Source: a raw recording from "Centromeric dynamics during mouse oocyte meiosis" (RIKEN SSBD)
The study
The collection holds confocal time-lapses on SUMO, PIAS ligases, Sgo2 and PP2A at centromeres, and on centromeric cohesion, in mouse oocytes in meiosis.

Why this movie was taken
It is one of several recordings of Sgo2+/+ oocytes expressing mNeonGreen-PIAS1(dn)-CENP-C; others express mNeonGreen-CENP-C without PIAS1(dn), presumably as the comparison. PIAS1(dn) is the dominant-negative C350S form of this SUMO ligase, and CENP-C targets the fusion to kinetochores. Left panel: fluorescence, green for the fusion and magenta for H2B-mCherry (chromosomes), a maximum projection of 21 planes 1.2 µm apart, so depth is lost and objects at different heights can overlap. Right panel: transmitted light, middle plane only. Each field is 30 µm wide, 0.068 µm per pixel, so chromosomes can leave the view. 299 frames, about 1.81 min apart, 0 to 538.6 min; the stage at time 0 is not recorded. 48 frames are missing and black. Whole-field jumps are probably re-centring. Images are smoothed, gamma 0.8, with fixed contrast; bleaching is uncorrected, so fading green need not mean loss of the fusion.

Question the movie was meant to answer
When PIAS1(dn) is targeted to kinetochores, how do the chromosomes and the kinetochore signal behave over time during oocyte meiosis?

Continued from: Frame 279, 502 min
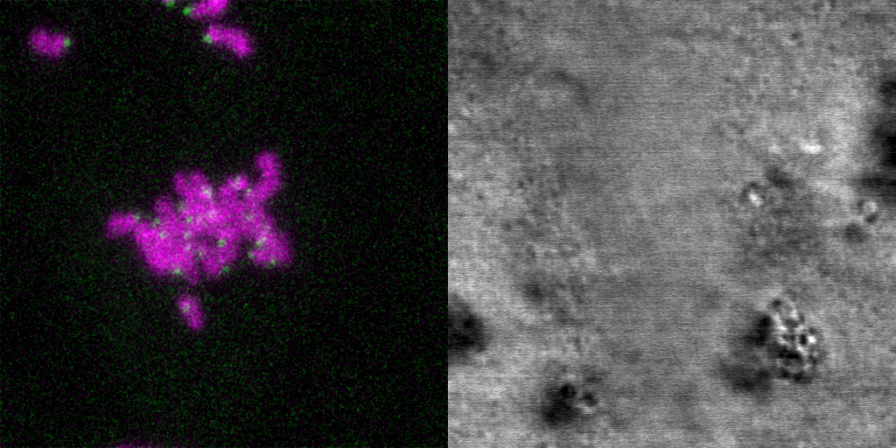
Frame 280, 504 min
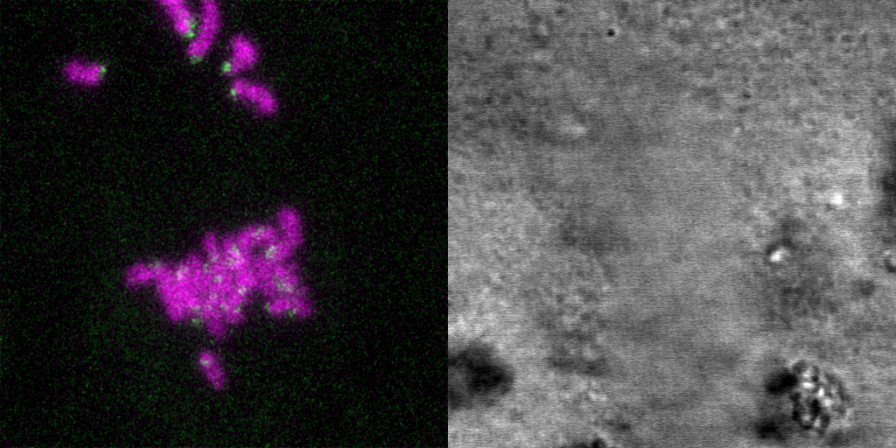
The oocyte remains in a disordered prometaphase II-like state, and this single time step brings no plate or anaphase. The chromosomes and nearby cytoplasmic granules shift together by about 4 µm, so nearly all the apparent movement is re-centring or drift. The main group stays irregular, about 12 by 9 µm, with one rod still beyond its far side. Within it, a lobe facing the polar group becomes smaller, probably through local chromosome movement or rotation rather than renewed alignment.

The shift brings more of the polar group into view: five rods keep their PIAS1(dn)-CENP-C foci toward a shared centre and their arms outward, which supports continued attachment to microtubules converging near one pole. The outlying rod of this group moves about 2 µm relative to the main group, partly toward its polar neighbours with its focus leading. This could be kinetochore-led transport, but one step cannot exclude rotation. The single terminal foci do not settle whether these are chromatids or dyads.

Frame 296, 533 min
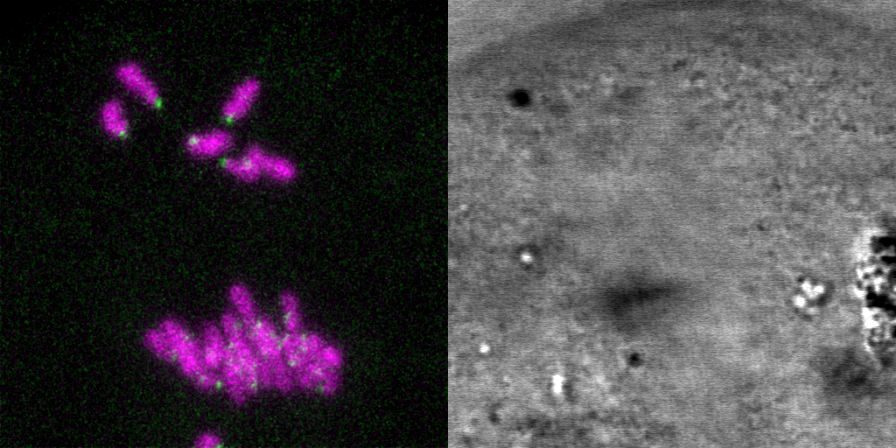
The oocyte partly rebuilds its plate while chromosomes stay stranded toward both sides, continuing the unstable prometaphase II-like cycle. Between 513 and 519 min the main group tightens along the probable spindle axis from about 9.5 to 8 µm. By 528 min it widens to about 13 µm, with many rods parallel to the axis, as expected if opposing pulls orient them again. Rods still jut toward the polar group, and PIAS1(dn)-CENP-C foci are scattered through the band rather than in two clear rows. No anaphase is visible.

The polar group stays about 15 µm away, foci inward, so those kinetochores are probably still held near one pole, now seen a few micrometres beneath smooth cortex. Two of its rods have come into contact, which need not mean they are sisters.

Beyond the far side, at least two bodies are visible by 519-528 min; one swings out and back rather than congressing. Unbalanced attachment of single chromatids would fit stragglers on both sides, but neither their identity nor PIAS1(dn) as the cause is established.

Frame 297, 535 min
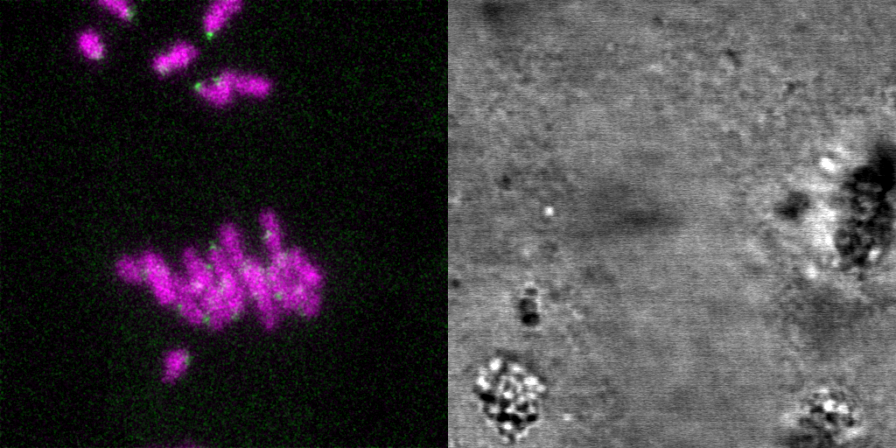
The oocyte remains in its unstable prometaphase II-like state, with no anaphase over this single step. Both chromosome groups and the nearby stray body shift together by about 5 µm, so most of the displacement is re-centring or drift.

Within the band, individual chromosomes still move independently. Relative to their neighbours, one rod jutting toward the polar group retracts by about 1 µm while another extends slightly further, and a rod now stands out more clearly on the far side. These opposite movements suggest unequal pulls on separate chromosomes, although tilt could contribute. PIAS1(dn)-CENP-C foci remain scattered through the band rather than forming two rows.

The far-side body is now fully in view, about 7 µm from the band's centre. It is a short rod with one weak focus on its band-facing side, and it comes no closer. Another body enters at the edge of view beyond it, supporting stragglers on both sides. Neither can be identified as a chromatid or a dyad.

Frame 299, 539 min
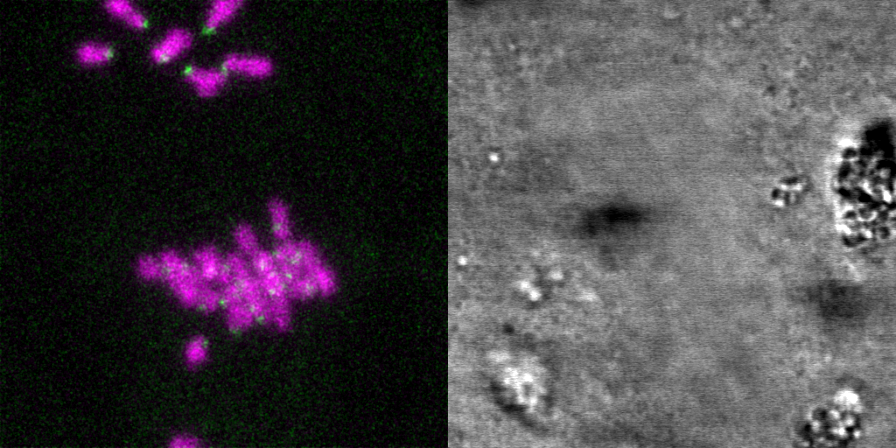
The oocyte ends the recording still in its unstable prometaphase II-like state, roughly 415 min after anaphase I, with no stable plate or second anaphase. The band stays about 13 µm long, though its parallel rods merge into a denser mass by 539 min, and two still jut toward the polar group. PIAS1(dn)-CENP-C foci remain scattered. The far-side body moves about 1 µm closer by 537 min but does not join.

At the polar group, six bodies now keep foci inward, one having turned its focus toward the shared centre, which supports kinetochores held near one pole. The foci of the touching pair move from about 1.3 to 2.4 µm apart, one at a free tip and one at the junction. This suggests two independently pulled chromatids, although rotation, or a dyad with parting sister centromeres, remains possible.

Kinetochore-targeted PIAS1(dn) therefore permitted homologue separation, followed by lasting misalignment. Premature sister separation probably contributes; attributing it to PIAS1(dn) needs the CENP-C comparison.

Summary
In meiosis I, arm cohesin and crossovers hold homologues together against spindle pull until separase cuts the cohesin. Centromeric cohesion, protected by Sgo2-PP2A, normally keeps sisters paired until anaphase II. This oocyte began in prometaphase I with scattered bivalents, which gathered into an uneven band by 52 min. One chromosome strayed by 23 min and had not joined when last seen at 117 min. A first homologue appears to have parted at 119 min, all had separated by 123 min, and the sets moved about 22 µm apart by 132 min. The cortex formed a cleft by 148 min. A curved boundary around the second set from 244 min favours a polar body, but closure was never proven. Without visible decondensation, the chromosomes spread into a ring with kinetochores inward by 199-208 min, probably around a new spindle, then scattered at 217-231 min. Plate-like arrays formed near 351 and 408-443 min but loosened each time; a partial band returned by 528 min. At 539 min six bodies remained near a probable pole, others lay beyond the far side, and no second anaphase had occurred.

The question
The movie answers this partly. PIAS1(dn)-CENP-C stayed in kinetochore foci throughout, homologues separated (119-123 min), and the chromosomes later failed to hold a plate (374, 502 and 539 min). Foci often formed close pairs soon after anaphase I (137-208 min). From about 231-237 min roughly 25 rods could be told apart, many with a single terminal focus, and at 486-488 min two touching rods parted, one joining the polar group. These suggest that sister centromeres parted prematurely, after rather than during anaphase I. In mouse oocytes Sgo2 leaves centromeres in late anaphase I and returns in meiosis II (PMC12436617), so protection could fail in that window. Overlap prevents a firm count, and unresolved pairs remain possible. Later dimming of foci could be bleaching.

A second PIAS1(dn) oocyte (L5) repeats the sequence: anaphase I by 74 min, scattering at about 154-168 min, then the same split groups. A third (L7) stays in meiosis I for its whole recording. Two CENP-C recordings (L2, L4) last 437 min; one enters anaphase I only at about 414 min and the other not at all. Neither reaches meiosis II, so they cannot show whether the later scatter is caused by PIAS1(dn), and unequal or unknown starting stages forbid comparing anaphase times.

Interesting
1. Anaphase I began although one chromosome had stayed about 16-17 µm from the band until 117 min. No chromosome strayed comparably in meiosis I in L5, L7 or the two CENP-C oocytes, so this is not a regular effect of the fusion. It could reflect the weak response of the oocyte checkpoint to few misaligned chromosomes (PMC3898714), or a checkpoint weakened by the fusion. Confidence is moderate, because the chromosome was out of view at onset. Imaging Mad2 and securin in a wider field, with both fusions, would test this.

2. Chromosomes formed a ring, kinetochores inward (199-217 min), just before scattering. Kinetochores may capture a growing central spindle before bipolarity is established, so that elongation disperses them. Confidence is moderate for the arrangement and low for the mechanism. Labelled microtubules and pole markers, plus Eg5 inhibition, would test it.

3. Plates repeatedly formed and loosened while a polar group lost and regained chromosomes, kinetochores facing a shared centre. Single chromatids that cannot biorient might drive this cycling, as chromatids in mouse oocytes move from one end of the spindle to the other (PMC3898714); attachment correction might instead be overactive. Confidence is high for the cycling and low for its cause. Chromosome spreads with centromere counts and Rec8 staining, live chromatid tracking, and mild Aurora B/C inhibition could separate these explanations.

